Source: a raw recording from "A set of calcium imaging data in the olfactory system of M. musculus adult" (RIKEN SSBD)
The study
The authors use in vivo two-photon GCaMP imaging in adult mice to record sensory neuron cell bodies, their axon terminals in olfactory bulb glomeruli, and mitral/tufted cells, comparing activity during nasal airflow (natural, artificial sniffing or continuous) and during odors at several dilutions.

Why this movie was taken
It is one trial of an odor and airflow series; the record pairs it with a continuous-airflow trial at the same dilution. It shows olfactory bulb mitral/tufted cells, probably dendrites in glomeruli (inferred). GCaMP (variant not recorded) brightens when calcium rises. Odor (benzaldehyde 1:10000) and periodic airflow (one artificial sniff per 0.6 s) are inferred from file labels, the airflow also from the series' signals. Both panels show the same 509 x 24 µm strip (0.66 µm per pixel, enlarged 3x). Top: fluorescence (gray). Bottom: dF/F against the mean of 41-46 s, blurred: black no change, red +30%, yellow +80%, white +150% or more, blue -25%, cyan -50%. The 188 frames, 0.106 s apart, each average 3 scans and cover 41.0-60.8 s of a 315 s recording. First of six odor onsets is inferred at about 48 s, not recorded. No motion or bleaching correction; detector offset not subtracted.

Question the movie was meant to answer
Does calcium in the strip change with the artificial sniffs or with odor, and if so where, when and in which direction?

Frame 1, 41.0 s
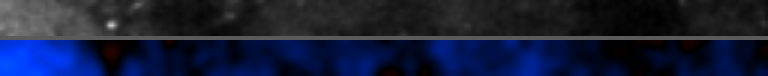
Mitral and tufted cells are the output neurons of the olfactory bulb, and this strip probably cuts through their apical dendritic tufts. Each tuft normally occupies one glomerulus, where it receives glutamate from axons of sensory neurons that share one odorant receptor. Depolarization opens calcium channels and NMDA receptors, and GCaMP brightens. Local interneurons inhibit the tufts and can push calcium below its resting level. Other work shows that many sensory neurons also respond to air pressure, and that sensory and output neurons lock to the sniff without odor [PMC7378796]. This trial asks whether artificial sniffs every 0.6 s drive these glomeruli, and what dilute benzaldehyde, expected near 48 s, adds or suppresses.

One end of the strip holds the strongest GCaMP signal, a diffuse patch about 60 µm wide that fits part of a glomerular tuft. Its neighbours are dimmer, and the compact bright spot beside it may be a small cell body or process.

Calcium in that patch is now roughly 25% below its 41–46 s average, with weaker, patchier deficits of 5–10% elsewhere; the spot hardly differs from its mean. Because no odor is expected yet, the tuft must brighten later in this baseline window. This is probably a trough between sniff-driven rises, but one frame cannot exclude slow drift or tissue motion.

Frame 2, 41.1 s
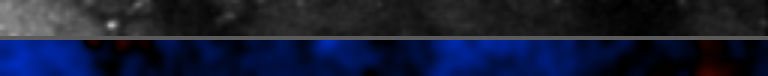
Calcium in the end tuft has started to climb. Within about 0.1 s its GCaMP signal recovers from roughly 30% below its average to about 15% below, and the patch brightens in the raw fluorescence too. The middle of the strip stays slightly below its own mean, with some places a little lower than before. The tuft's rise is therefore local, which argues against a change in overall illumination. The compact spot beside it keeps its position and sharpness, so a large tissue shift is also unlikely.

A rise this quick fits a burst of glutamate from sensory axons depolarizing the tuft and letting calcium in, probably the start of a sniff-driven response. This supports the trough reading over slow drift, but one step cannot show a rhythm; a return near 0.6 s later would. The faint positive patch near the far end is no larger than frame-to-frame flicker.

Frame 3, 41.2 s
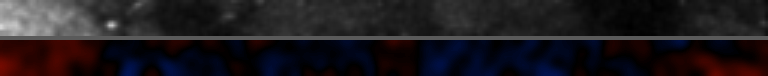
Calcium in the end tuft keeps rising, and faster. GCaMP there goes from about 15–20% below its average to roughly 5–15% above it, a larger step than the previous one, and the patch clearly brightens in raw fluorescence. Three frames climbing in the same direction over about 0.2 s are hard to explain by flicker. They fit sensory-axon glutamate still depolarizing the mitral and tufted dendrites, with calcium entry outpacing removal and GCaMP's own kinetics smoothing the rise.

The response now looks less local than I said at 41.1 s: the middle of the strip recovers to just under its mean, and the far end becomes slightly positive. Probably several glomeruli share this airflow-timed input with different strengths, although out-of-focus neuropil could contribute to the weaker changes. The compact spot stays in place, which argues against a sideways shift but does not exclude a focus change. No odor is expected yet, so a sniff-driven rise remains the likeliest reading.

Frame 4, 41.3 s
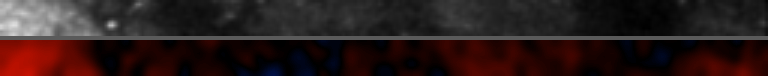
Calcium in the end tuft is still rising, with GCaMP now roughly 20–25% above its average, up from about 5–10%. From the first frame's trough, the patch has brightened by about two-thirds in 0.3 s. The climb shows no clear plateau, so calcium is probably still entering the mitral and tufted dendrites, or the indicator is still catching up with an earlier burst of sensory-axon glutamate.

The response now reaches dimmer parts of the strip. A broad stretch past the middle moves from slightly below its mean to about 10% above it, and the far end rises a little further, while the region between the compact spot and the middle stays near its mean. This patchwork fits several glomeruli sharing one airflow-timed input with unequal strength. The dim regions' true changes may be larger, because the detector offset remains in their baseline. Spreading neuropil signal or a focus shift could still contribute, and only a fall and second rise would establish sniff timing.

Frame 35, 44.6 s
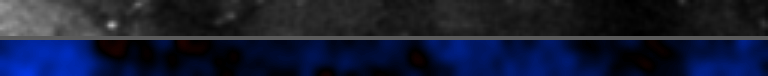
The end tuft is being driven at every artificial sniff. After the peak at 41.3 s its calcium falls to a trough at 41.6 s and then completes five more cycles, with low points near 42.2, 42.8, 43.4, 44.0 and 44.6 s. The spacing of 0.60 s matches the sniff period, which settles the question left by a single rise. GCaMP swings between roughly 10–20% above and 15–20% below its average. Each cycle probably reflects a burst of sensory-axon glutamate, after which calcium pumps, perhaps helped by interneuron inhibition, clear the dendrites.

The dimmer tissue shares the rhythm with smaller swings: about 10% either side of the mean in the stretch past the middle, and about 5% in the stretch before the middle and at the far end. These swings are underestimated because the detector offset remains in their baseline. The stretch past the middle tends to trail the end tuft, so glomeruli probably differ in timing as well as strength. The far end is low during the cycle at 44.1–44.5 s, but one weak cycle does not make a lead. The compact spot stays sharp and in place, so focus change is unlikely. Odor is not expected yet.

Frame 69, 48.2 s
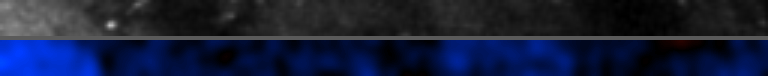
The tufts keep cycling with the airflow, and no odor response has appeared yet. The end tuft runs through six more sniffs, with low points near 45.2, 45.8, 46.4, 47.0, 47.6 and 48.2 s, reaching about 17–22% below its average and peaking 10–22% above it. The depth at 48.2 s falls within that range, so nothing suggests odor-driven inhibition. The tuft's mean over several sniffs stays level, so bleaching is negligible on this scale and the sensory drive is not fading.

The stretch past the middle trails the end tuft by about 40 ms across the baseline cycles. That is less than one frame, but it shows up when many cycles are combined. Slower sensory input or local inhibition could cause it; glutamate input to glomeruli responding to one odor spreads over a comparable few tens of milliseconds in other work [PMC8059884].

The far end brightens unusually at 47.9 s, up to about 25–30% in a patch at one edge, and drops before the tuft does. Over all the cycles, however, it follows the tuft closely, so this is probably one stronger local event. Odor may have just begun, but sensory transduction takes time.

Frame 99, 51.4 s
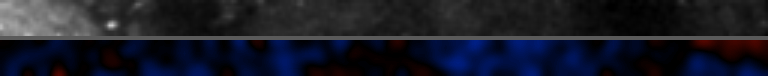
The glomeruli give a strong, brief excitation, very probably to benzaldehyde, across most of the strip. At 48.8 s calcium jumps to about 50% above average in the stretch between the compact spot and the middle, and to about 25% past the middle and at the far end, while the end tuft shows only its usual sniff rise. By 49.1 s the end tuft and the stretch past the middle are about 100% above average, the far end about 85%, and the stretch before the middle at least 140%. The dark tissue between them rises far less, so several separate tufts, probably in different glomeruli, respond together.

Calcium falls partly by 49.4 s, peaks again at 49.6–49.7 s slightly lower, and is near its mean in the end tuft by 50.0 s. The dips fall on the sniff schedule. However, the paired continuous-airflow trial gives the same double peak without a baseline rhythm, so pulsed odor delivery may set this spacing.

A small structure beside the compact spot stays about 30% up until 50.2 s, perhaps a slower dendrite or cell. The spot keeps its place, so movement cannot explain the event. Ordinary cycling resumes from 50.2 s, with troughs at 50.6 and 51.2 s. Odor timing is not recorded, so a valve pressure pulse is not excluded.

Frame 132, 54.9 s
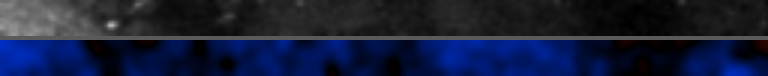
The odor response is over, and the tufts are again driven only by the sniffs. The end tuft's low points come every 0.60 s from 51.8 to 54.8 s, about 19–25% below its average. Its peaks reach only about 4–14% above, compared with 9–22% before the odor. Averaged over several sniffs its calcium sits about 5% lower than in the baseline, while the swing itself has shrunk by less than a tenth. The sniff still delivers nearly the same drive here, on a slightly lowered mean.

The rhythm is more clearly reduced in the dim stretches, where the swings are about a third smaller than before the odor. Receptor adaptation or lingering interneuron inhibition could do this. Bleaching is less likely, because the mean held level for 7 s before the odor. The continuous-airflow trial shows a similar small drop in the end tuft after its odor response, which also argues that the lowered mean does not depend on sniffing.

The stretch past the middle still trails the tuft, sinking a little over 10% below its mean at 54.9 s while the tuft recovers. The far end and the structures beside the compact spot show no lasting excitation.

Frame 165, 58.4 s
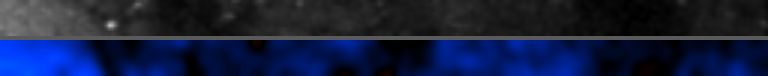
The tufts keep following the artificial sniffs, and no second excitation arises more than 8 s after the brief odor response ended. The end tuft's low points recur every 0.60 s, from 55.4 to 58.4 s, about 19–23% below its average. Its peaks vary from about 2% to 14% above average. Some of that variation comes from where the frames fall on each peak, but the tuft's mean over several sniffs remains about 5% below baseline, so the lowered state after the odor has not lifted there.

The sniff swings in the stretch past the middle and at the far end have grown back part of the way toward their baseline size. This fits partial recovery of sensory input or fading of local inhibition after the odor, though the change is small. The end tuft's swing has not grown back with them, so it does not share this recovery.

The stretch past the middle still trails the tuft on average, although at 58.3 s most of it falls together with the tuft and only its near edge stays high. The trend comes from many cycles and need not show in each one.

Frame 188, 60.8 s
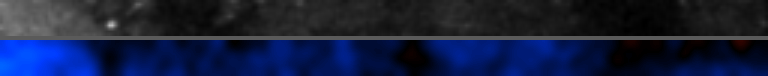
The tufts end this stretch still locked to the artificial sniffs, with no further odor-like excitation. The end tuft's low points fall near 59.0, 59.6, 60.2 and 60.8 s, each about 20–24% below its average, so the 0.60 s rhythm has continued unbroken through and after the odor response. Its mean over several sniffs is still almost 5% below baseline, and its swing is about 15% smaller than before the odor. A slow loss of sensory drive, persistent local inhibition or mild bleaching could each contribute at this size.

The stretch past the middle is closer to its earlier state: its mean has nearly returned and its swing is almost back to the baseline size. Recovery therefore differs between neighbouring glomeruli, which argues against a single change in illumination or focus.

The timing difference persists. That stretch still holds about 7–8% above its mean at 60.6 s, when the end tuft has already slipped to average, and falls afterwards. The far end follows with small swings and shows no consistent lead. The unequal strength and timing are best explained by different sensory drive or local inhibition in each glomerulus.

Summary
Mitral and tufted cell dendrites in this strip probably receive glutamate from sensory axons at each artificial sniff. Calcium enters and is largely cleared before the next one. GCaMP in the end tuft rises and falls every 0.60 s throughout, usually between 5–20% above and 15–25% below its average. The dimmer stretches join with smaller swings, and the one past the middle trails by about 40 ms.

At 48.8 s a much larger excitation begins. It appears first in the stretch between the compact spot and the middle, and one frame later in the end tuft. By 49.1 s calcium is about 100% above average in the end tuft and the stretch past the middle, about 85% at the far end, and at least 140% before the middle, where the display reaches its ceiling. It falls partly by 49.4 s, peaks again at 49.6–49.7 s and is largely gone by 50.0 s. Ordinary cycling then resumes on a slightly lower mean.

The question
Yes to both. Calcium follows the artificial sniffs wherever there is clear tuft signal, most strongly in the end tuft. The paired continuous-airflow trial lacks this 0.6 s rhythm, which ties it to the airflow. Calcium also rises strongly at 48.8–50.0 s in several separate compartments of the strip, very probably because of benzaldehyde. The same event occurs at nearly the same time in the paired trial. No lasting excitation or strong suppression follows, only a mean about 5% lower in the end tuft.

Odor timing is inferred from signals like these, so the delay from the nominal 48 s is not a measured latency. Without a blank-valve trial, a pressure pulse at odor onset is not excluded. Tissue movement is unlikely, because the compact spot keeps its place.

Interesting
1. Airflow and odor rank the glomeruli differently. The end tuft has the largest sniff swing, about 16% either side of its mean, but the stretch before the middle, which swings only about 6%, gives the largest odor response. The odor-to-sniff ratio is about 6 in the first and over 20 in the second, and a fixed detector offset cannot change a ratio within one region. Different receptor sensitivities probably explain it. I am confident of the difference, less of the cause; more odors at the same airflow would test it.

2. The odor response has two peaks about 0.6 s apart, and so does the continuous-airflow trial. Sniffing is therefore not needed for the double peak; pulsed odor delivery is the likeliest cause. Peaks are about 1.3–1.5 times larger with sniffs, which could mean that airflow and odor inputs add, but this is one pair of trials. Recording odor at the nose and shifting the pulses relative to the sniff would separate these.

3. After the response the end tuft's mean falls about 5% and the sniff swings shrink, partly recovering in the dim stretches but not in the end tuft. A similar drop in mean follows the odor in the paired trial, and there was no decline beforehand, so adaptation or local inhibition is more likely than bleaching alone. I am moderately sure of the change and unsure of the cause. Comparing all six odor presentations with blanks, and blocking GABA receptors locally, would help.

